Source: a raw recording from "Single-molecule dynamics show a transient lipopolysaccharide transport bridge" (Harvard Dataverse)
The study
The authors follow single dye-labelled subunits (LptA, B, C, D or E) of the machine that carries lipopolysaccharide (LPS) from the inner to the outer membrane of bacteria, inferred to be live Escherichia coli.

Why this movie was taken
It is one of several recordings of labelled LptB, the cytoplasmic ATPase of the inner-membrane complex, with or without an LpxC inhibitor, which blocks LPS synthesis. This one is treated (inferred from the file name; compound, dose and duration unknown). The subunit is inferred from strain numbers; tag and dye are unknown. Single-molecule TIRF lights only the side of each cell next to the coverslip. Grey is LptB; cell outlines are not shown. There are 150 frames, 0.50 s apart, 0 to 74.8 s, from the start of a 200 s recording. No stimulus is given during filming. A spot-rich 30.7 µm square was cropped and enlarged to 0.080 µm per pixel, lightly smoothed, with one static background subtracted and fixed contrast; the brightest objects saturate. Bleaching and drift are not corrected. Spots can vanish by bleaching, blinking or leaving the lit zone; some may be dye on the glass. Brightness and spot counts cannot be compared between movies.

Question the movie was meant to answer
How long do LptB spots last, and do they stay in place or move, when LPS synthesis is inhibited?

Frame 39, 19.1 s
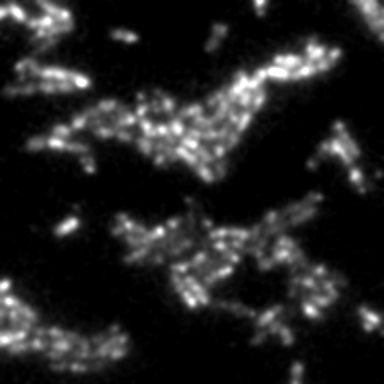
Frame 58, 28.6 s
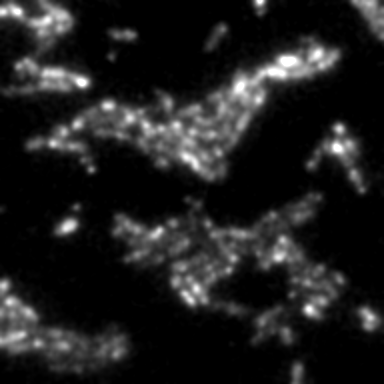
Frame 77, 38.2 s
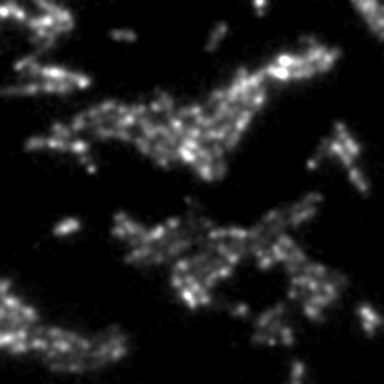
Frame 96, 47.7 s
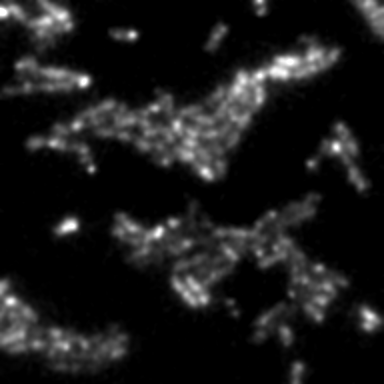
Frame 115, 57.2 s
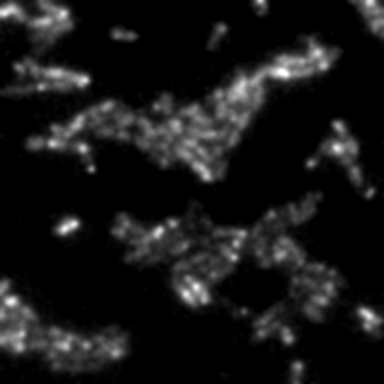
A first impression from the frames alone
One cell gathers its LptB toward one half, then loses most of it within seconds. In the frames, the cell shows faint, extended LptB until about 34 s. The signal then concentrates in the far half as a bright spot (about 36 to 41 s), and only dots remain from about 43 s. Neighbouring cells a few micrometres away keep their pattern, so uniform bleaching does not explain it. Redistribution followed by loss within one cell could mean plasmolysis or envelope failure in an LPS-starved cell, with contents collecting toward one end before escaping. Alternatively, the cell may have tilted and lifted out of the TIRF zone. LptB alone cannot tell these apart. This is the only whole-cell event of this kind in the clip.

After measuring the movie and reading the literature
One drug-treated bacterium's label gathers, then mostly vanishes
In one bacterium treated with a drug that blocks lipopolysaccharide synthesis, the LptB label spread along the rod suddenly gathered into one compact blob for about five seconds and then mostly disappeared; the cell may have burst or may have lifted off the glass, and this recording cannot show which.

First, what is missing: no brightfield, membrane stain or leak dye exists for this cell, and the recording was cut at 74.8 of 200 s. The cause therefore cannot be tested here, and one comparison came out against a drug-specific reading.

LptB is the ATPase of LPS export, on the cytoplasmic face of the inner membrane, so its label should outline a healthy rod. In one thin, dim cell it does until 35.6 s. Then, within one or two frames, the left part halves, the far tip falls by a third and the middle brightens by half, while the total stays near its prior level (44.8 to 45.8). The blob is wider than a glass-bound spot and lies inside the rod. Five seconds later, at 41-43 s, the signal drops threefold. Dots then wander over the old footprint and recover part of the signal. Drift, repeated frames and saturation are excluded, and a dim neighbour keeps its label. The event is real, in 1 cell.

A mask of the same shape placed on other cell signal found both steps in order in 0 of 4521 placements in the four treated movies, and in 2 overlapping placements of 2366 in two untreated movies. That untreated site looks like spots moving and fading in a crowded raft, but part of it stays dark, and a combined score is higher in untreated movies. The thresholds were set after seeing the event. I therefore make no claim about the drug.

Envelope failure is my leading inference, at about 0.5: membrane carrying LptB retracts, persists briefly and is then mostly lost. The near-constant total while both ends empty argues against a tilting cell, whose lit footprint should shrink. But the total is noisy, TIRF sees only the lit side, and tilting with detachment stays at about 0.3. A chance mix of bleaching and bright spots is about 0.15. Plasmolysis alone does not explain the threefold loss. Widening to a sphere was tested and not shown.

The source record mentions no such event; the paper could not be opened. Lysis and dye entry after LpxC inhibition are known in E. coli (PMC10998244). Rod-to-round collapse within seconds, then explosion, is known in P. aeruginosa (PMC4834629), and ghosts and vesicles in phage lysis of E. coli (PMC10865782). What remains as new is at most one half-second-resolved record of LptB in a probably dying cell. The full 200 s recording, brightfield, and counts with a leak dye in treated and untreated cells would decide it.

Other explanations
1. The cell tilts or stands up and lifts out of the lit zone, about 0.3. For: darkens rod ends, gives a roughly cell-width blob, then loss; also explains partial return of signal and lasting dark patches in untreated cells. Against: the lit footprint shrinks several-fold, so the total should fall at step 1, but it stays near 1.0 (noise weakens this); the blob is inside the rod; independent dots later roam the old footprint. Not excluded.

2. Chance combination of bleaching, blinking and one or a few bright mobile LptB spots, about 0.15. For: bright transient spots occur earlier in this cell (frames 10, 26); untreated movies give one qualifying site and higher scores. Against: 0 of 4521 placements in the four treated movies, this one included; diffuse label along the rod fades together while a dim neighbour keeps 26.2 of 27.6.

3. Reversible plasmolysis alone, about 0.04. For: the inner membrane can retract without loss. Against: later threefold loss and no diffuse re-expansion by 74.8 s.

4. Drift, focus, saturation, splicing, about 0.01.

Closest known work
Nearest by treatment: PMC10998244 (opened with find). LpxC inhibitors in E. coli: optical density falls at higher doses; CHIR-090-treated cells grow almost 2 h, then lyse; after 5 h at 1.5x MIC only about 50% to under 30% remain intact by propidium iodide. Same: drug class, organism (inferred). Differs: populations and end points; no seconds-scale view, no LptB.

Nearest by sequence: PMC4834629 (opened with find). P. aeruginosa rod to round in under 5-10 s, 86% of round cells last under 60 s, then explosion and vesicles. Differs: species, endolysin cause.

PMC10865782 (opened with find): lambda lysis of E. coli, polar blowout, rod-shaped ghosts, vesicles. Differs: phage cause.

PMC11612287 (opening only): complement breaks the E. coli envelope; different cause.

Left as new: at most one half-second-resolved record of LptB during probable death of one LpxC-inhibited cell.

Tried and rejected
Drift, duplicate frames, saturation and uniform bleaching: rejected as causes.

Swelling to a sphere wider than the rod: not supported; dropped.

Drug-specific event: not supported. No second case in three treated movies, and the only site passing the mask test is untreated.

Uniqueness by score: not supported; two untreated movies score higher.

Other look-alikes: hits viewed were spots bleaching or blinking, or rods keeping their glow. An untreated bright blob near x 160, y 243 changes over tens of seconds without sudden rod loss.

Processing: the view is a projection of the lit side, so a change of height or tilt could mimic collapse. Background subtraction with black clipping can exaggerate the final darkness of the tip; light smoothing widens spots slightly. None of these creates the step at frame 73, since the processing is fixed over time. Choosing the most striking cell of a crop, and ending at 74.8 of 200 s, biases toward rare events and hides any later recovery.

